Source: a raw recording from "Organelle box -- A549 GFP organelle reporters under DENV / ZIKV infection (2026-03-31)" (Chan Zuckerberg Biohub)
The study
Live A549 human lung adenocarcinoma cells, each well carrying one GFP-tagged organelle marker, were imaged in 3D every 6 hours on a spinning-disk confocal. Conditions were Dengue virus, Zika virus and two uninfected replicate wells. Filming began a few hours after virus was added to the infected wells; no dose is given.

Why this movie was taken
It is one of 17 uninfected control fields with this marker, from well B6, for comparison with infected wells; it was not chosen for what it shows. Left: GFP-tagged RAB11A, a marker for recycling endosomes, as a maximum projection that may not span the cells' whole depth. Right: label-free phase of the same field, one plane, reconstructed from brightfield. Four frames at 0, 6, 12 and 18 h after the first; 0.352 µm per pixel. Contrast is fixed, gamma is 0.7 and the brightest parts can saturate. Bleaching, drift and focus are uncorrected. Cells can move, divide or detach unseen between frames. Fields of one well may overlap and are not independent replicates.

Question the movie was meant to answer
Without virus, what do the RAB11A signal and the cells' number, shape and arrangement look like over 18 h, and does anything change?

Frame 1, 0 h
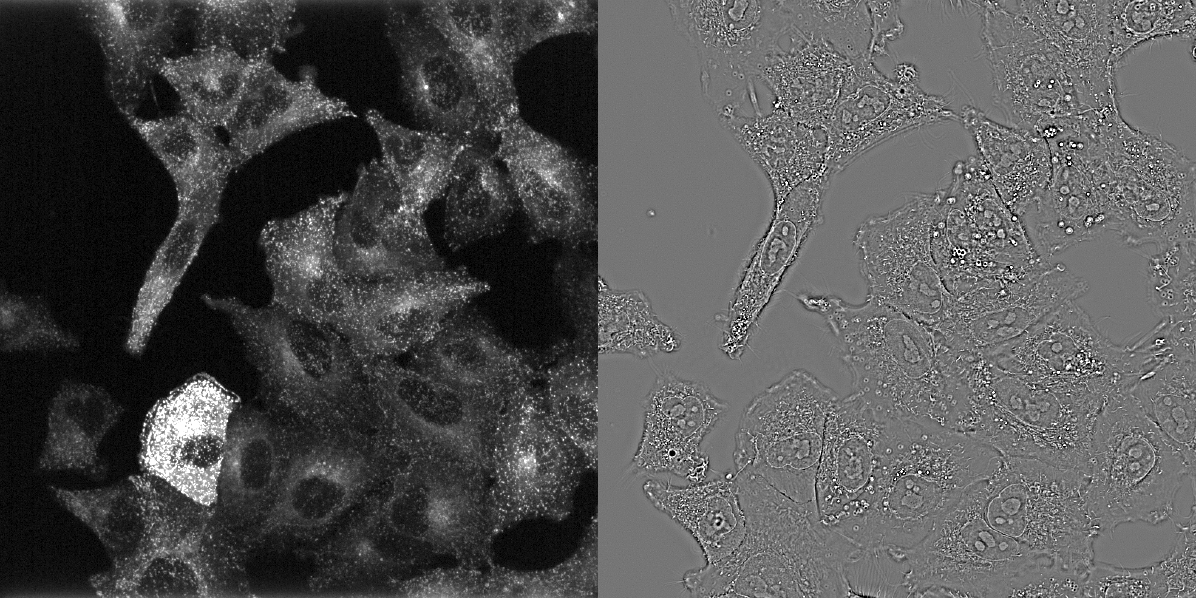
These A549 cells, from a human lung adenocarcinoma, are sorting internalised membrane through RAB11A-positive recycling endosomes. From other work, GTP-bound RAB11A sits on these membranes and recruits effectors, including FIP proteins that link to myosin V and microtubule motors, which carry receptors and adhesion proteins from a compartment near the centrosome back to the surface. GDP-bound RAB11A is extracted into the cytosol. This uninfected well asks how far that system, and the cell layer, drift over 18 h without virus, since Dengue and Zika remodel host membranes.

At the start the layer is subconfluent: spread, flat cells form joined islands around open substrate, with clear nuclei and nucleoli and no obvious rounded mitotic cells. RAB11A marks scattered puncta through the cytoplasm, and several cells add a juxtanuclear cluster, probably the pericentrosomal recycling compartment. Nuclei are largely dark; puncta over them probably lie above or below in the projection. A diffuse haze probably includes cytosolic RAB11A. Puncta also line some free edges and fill the tip of an elongated cell extending from an island, consistent with delivery to the margin, though a still cannot show direction. One cell is far brighter yet looks ordinary in phase, so it probably just expresses more tagged protein. A few cells carry conspicuous round vesicles or droplets of unknown identity.

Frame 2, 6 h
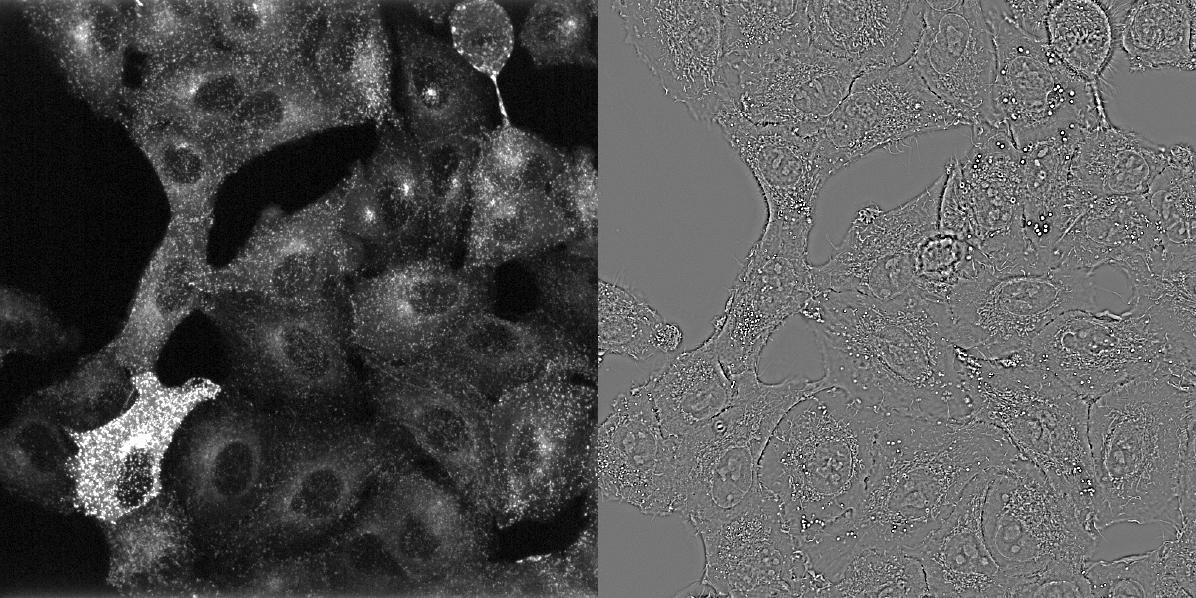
The layer knits itself together through cell migration and spreading while RAB11A stays on recycling endosomes. The elongated cell now bridges to the island below and meets a pointed neighbour at its side, leaving enclosed openings of substrate between joined cells. The RAB11A-bright cell shifts by roughly 20 µm, judged by its nucleus, and swaps its broad free margin for two protrusions. Puncta fill these arms and a cluster stays beside its nucleus, so recycling membrane travels with the cell as it changes shape. Recycled integrins and membrane probably support this movement, but the movie does not test that.

Near the top, one cell has rounded and stays tethered by a thin, RAB11A-rich process; premitotic rounding, tail retraction or detachment could each explain it. Another rounded body lies on the layer with little RAB11A signal, perhaps a loosened or dying cell. Two adjacent cells have compact RAB11A foci, possibly pericentrosomal. Without virus, then, shape and arrangement already change considerably, with no obvious field-wide redistribution of RAB11A.

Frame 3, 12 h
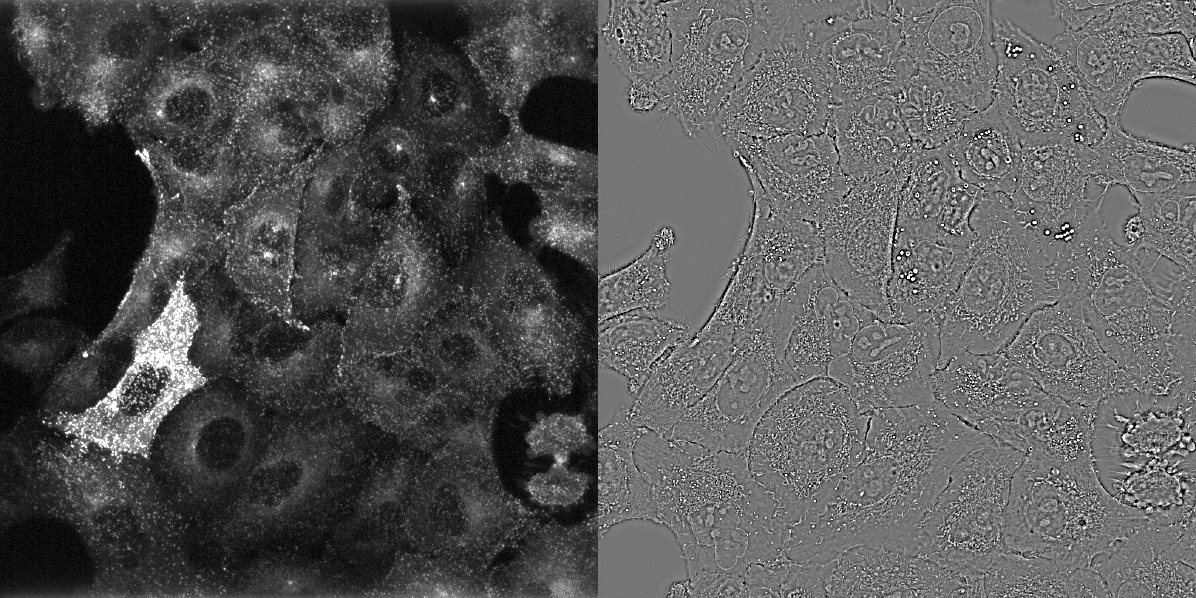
One A549 cell is completing division at the edge of the field: two rounded lobes, together about 32 µm long, stay joined by a neck about 5 µm wide, with retraction fibres anchoring them across exposed substrate. A spread cell occupied this spot at 6 h, so it probably rounded and divided in between. Its juxtanuclear RAB11A cluster has gone; puncta now spread through both lobes, and the signal peaks in the neck, at roughly 1.7 times the lobes. In other cells, RAB11 and FIP3 carry endosomes into the furrow and midbody, and losing FIP3 impairs abscission [PMC3310825], so recycling membrane has probably been redirected to the division site. The neck is thinner than the lobes, so thickness alone should not make it brighter.

Elsewhere the layer closes on itself. Cells have filled both openings around the bridging cell, probably by migration and spreading. The larger gap at the upper right, open since the start, has also shrunk, while two smaller ones have opened just below it where cells lay at 6 h, so neighbours still pull apart locally. The RAB11A-bright cell extends a tapered arm between neighbours toward one former opening, still packed with puncta. RAB11A also lines some cell borders and free-edge tips, and compact foci persist in several cells. The tethered round cell and the loose body are no longer visible; respreading, division or detachment remain possible.

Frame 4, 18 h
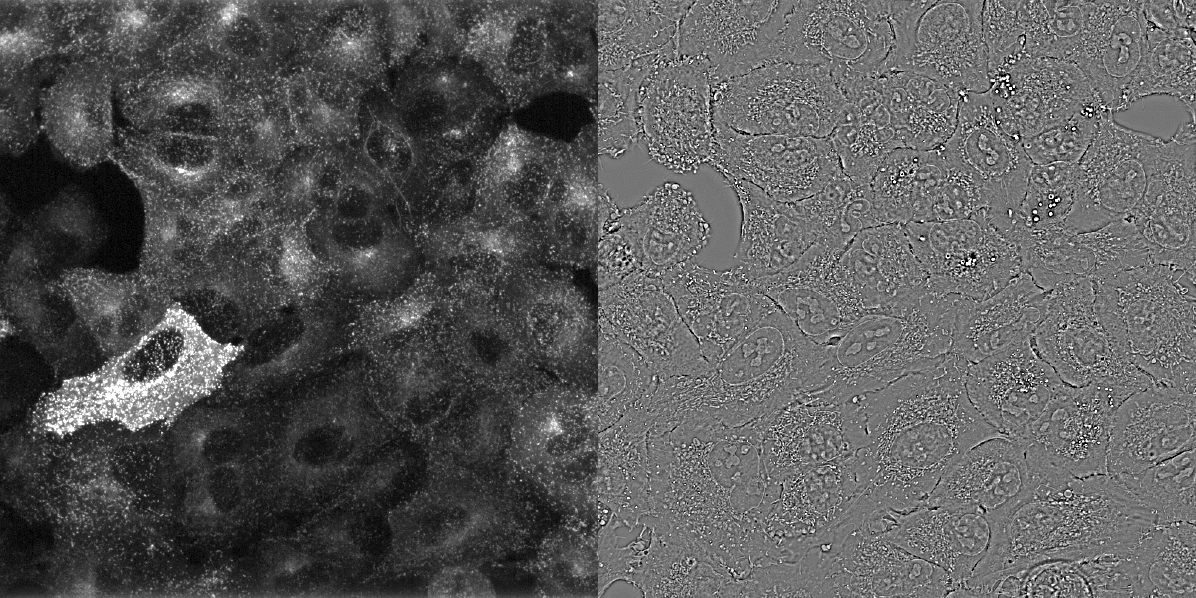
The A549 layer approaches confluence, cells covering about 97% of the field against 87% at 12 h, through spreading and migration plus division. Cells have closed most of the large gap at the left and narrowed the one at upper right. The cell that pointed a tapered process into the left gap now presents a rounded margin. Spread, relatively RAB11A-rich cells occupy the ground around the dividing cell; they probably include its respread daughters, and one again has a compact juxtanuclear cluster, as the mother had at 6 h. Recycling membrane has therefore probably regathered near the centrosome after division, though the 6 h step hides abscission.

Other cells are cycling too. Beside the RAB11A-bright cell, a weakly labelled cell that had one large nucleus (about 250 µm²) at 12 h is replaced by two adjacent nuclei of about 130 to 140 µm², each with its own RAB11A patch, so it has probably divided unseen. A rounded cell now sits at the lower edge of the field, possibly entering mitosis.

The RAB11A-bright cell shortens its arm toward the former opening and broadens away from it, while its nucleus moves only about 12 µm. Puncta again fill it and crowd beside the nucleus. Fine RAB11A-positive lines loop around one nucleus and run on for tens of micrometres; tubular recycling endosomes or thin membrane folds could explain them.

Over 18 h without virus, cell arrangement and individual RAB11A patterns change markedly, yet RAB11A stays punctate and juxtanuclear, with no coordinated field-wide redistribution. Infected wells should be read against that drift.

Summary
A549 cells sort internalised membrane through RAB11A recycling endosomes. From other work, RAB11A recruits FIP proteins and motors that return receptors and adhesion proteins to the surface from a pericentrosomal compartment. At 0 h, spread cells form islands around open substrate, with RAB11A in scattered puncta, juxtanuclear clusters and some free margins. By 6 h, the islands have joined; one cell is rounded on a RAB11A-rich tether and another rounded body lies on the layer. By 12 h, cells have filled two enclosed openings, and a dividing cell at the edge of the field has lost its juxtanuclear cluster while RAB11A peaks in the neck between its lobes. By 18 h, the layer is nearly confluent through spreading, migration and division; a presumed daughter again has a compact cluster, a second cell has probably divided unseen, and another is rounded. A RAB11A-bright cell, presumably the same one throughout, moves and changes shape while its puncta stay distributed through it. Recycling membrane therefore accompanies shape change and division, but four stills cannot show trafficking direction or whether recycling drives the movement.

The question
The movie answers this partly. Without virus, RAB11A stays punctate and juxtanuclear in all four frames: detected puncta stay at about 97 to 99 per 1000 µm² of cell area and average signal barely changes, so there is no coordinated redistribution. Individual cells do change; compact foci and broader patches both occur throughout, without a clear switch between them. Cell-covered area rises from about 68% to 80%, 87% and 97%, and visible nuclei from about 30 to about 50 by eye, although edge cells are uncertain and some cells may have entered the field. One division is caught at 12 h, another is inferred by 18 h. The rounded cell and body at 6 h leave some death or detachment possible. Bleaching and focus limit conclusions about brightness, and one field cannot represent the well: another field of this well closes similarly, but one from the other uninfected well starts and stays sparser.

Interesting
1. RAB11A is strong in both the 6 h tether and the 12 h division neck. Both are thinner than the cell bodies they join, so extra thickness is an unlikely cause in a maximum projection; narrow processes may concentrate recycling membrane. I am fairly sure of the enrichment, but unsure of its cause. Minute-scale imaging with a membrane marker, plus FIP3 depletion, would test delivery and its role in abscission.

2. RAB11A lines some cell borders at 12 h and one boundary between neighbours at 18 h, but the most striking 18 h lines loop around a nucleus and so are not simply junctional. Endosomes may be supplying maturing junctions in the first case; tubular endosomes or membrane folds may explain the second. In A549 cells, the RAB11 effector RCP supports N-cadherin recycling and migration [PMC5739595]. Confidence is low to moderate. N- and E-cadherin co-imaging, a microtubule marker and optical sections would separate these.

3. Some cells contain clustered round vesicles or droplets throughout, without obvious RAB11A rims. They could be lipid droplets, lamellar-body-like organelles or vacuoles. Their presence is clear, but their identity and any shared lineage are not. Neutral-lipid and LAMP1 or ABCA3 staining, with faster tracking, would test this.

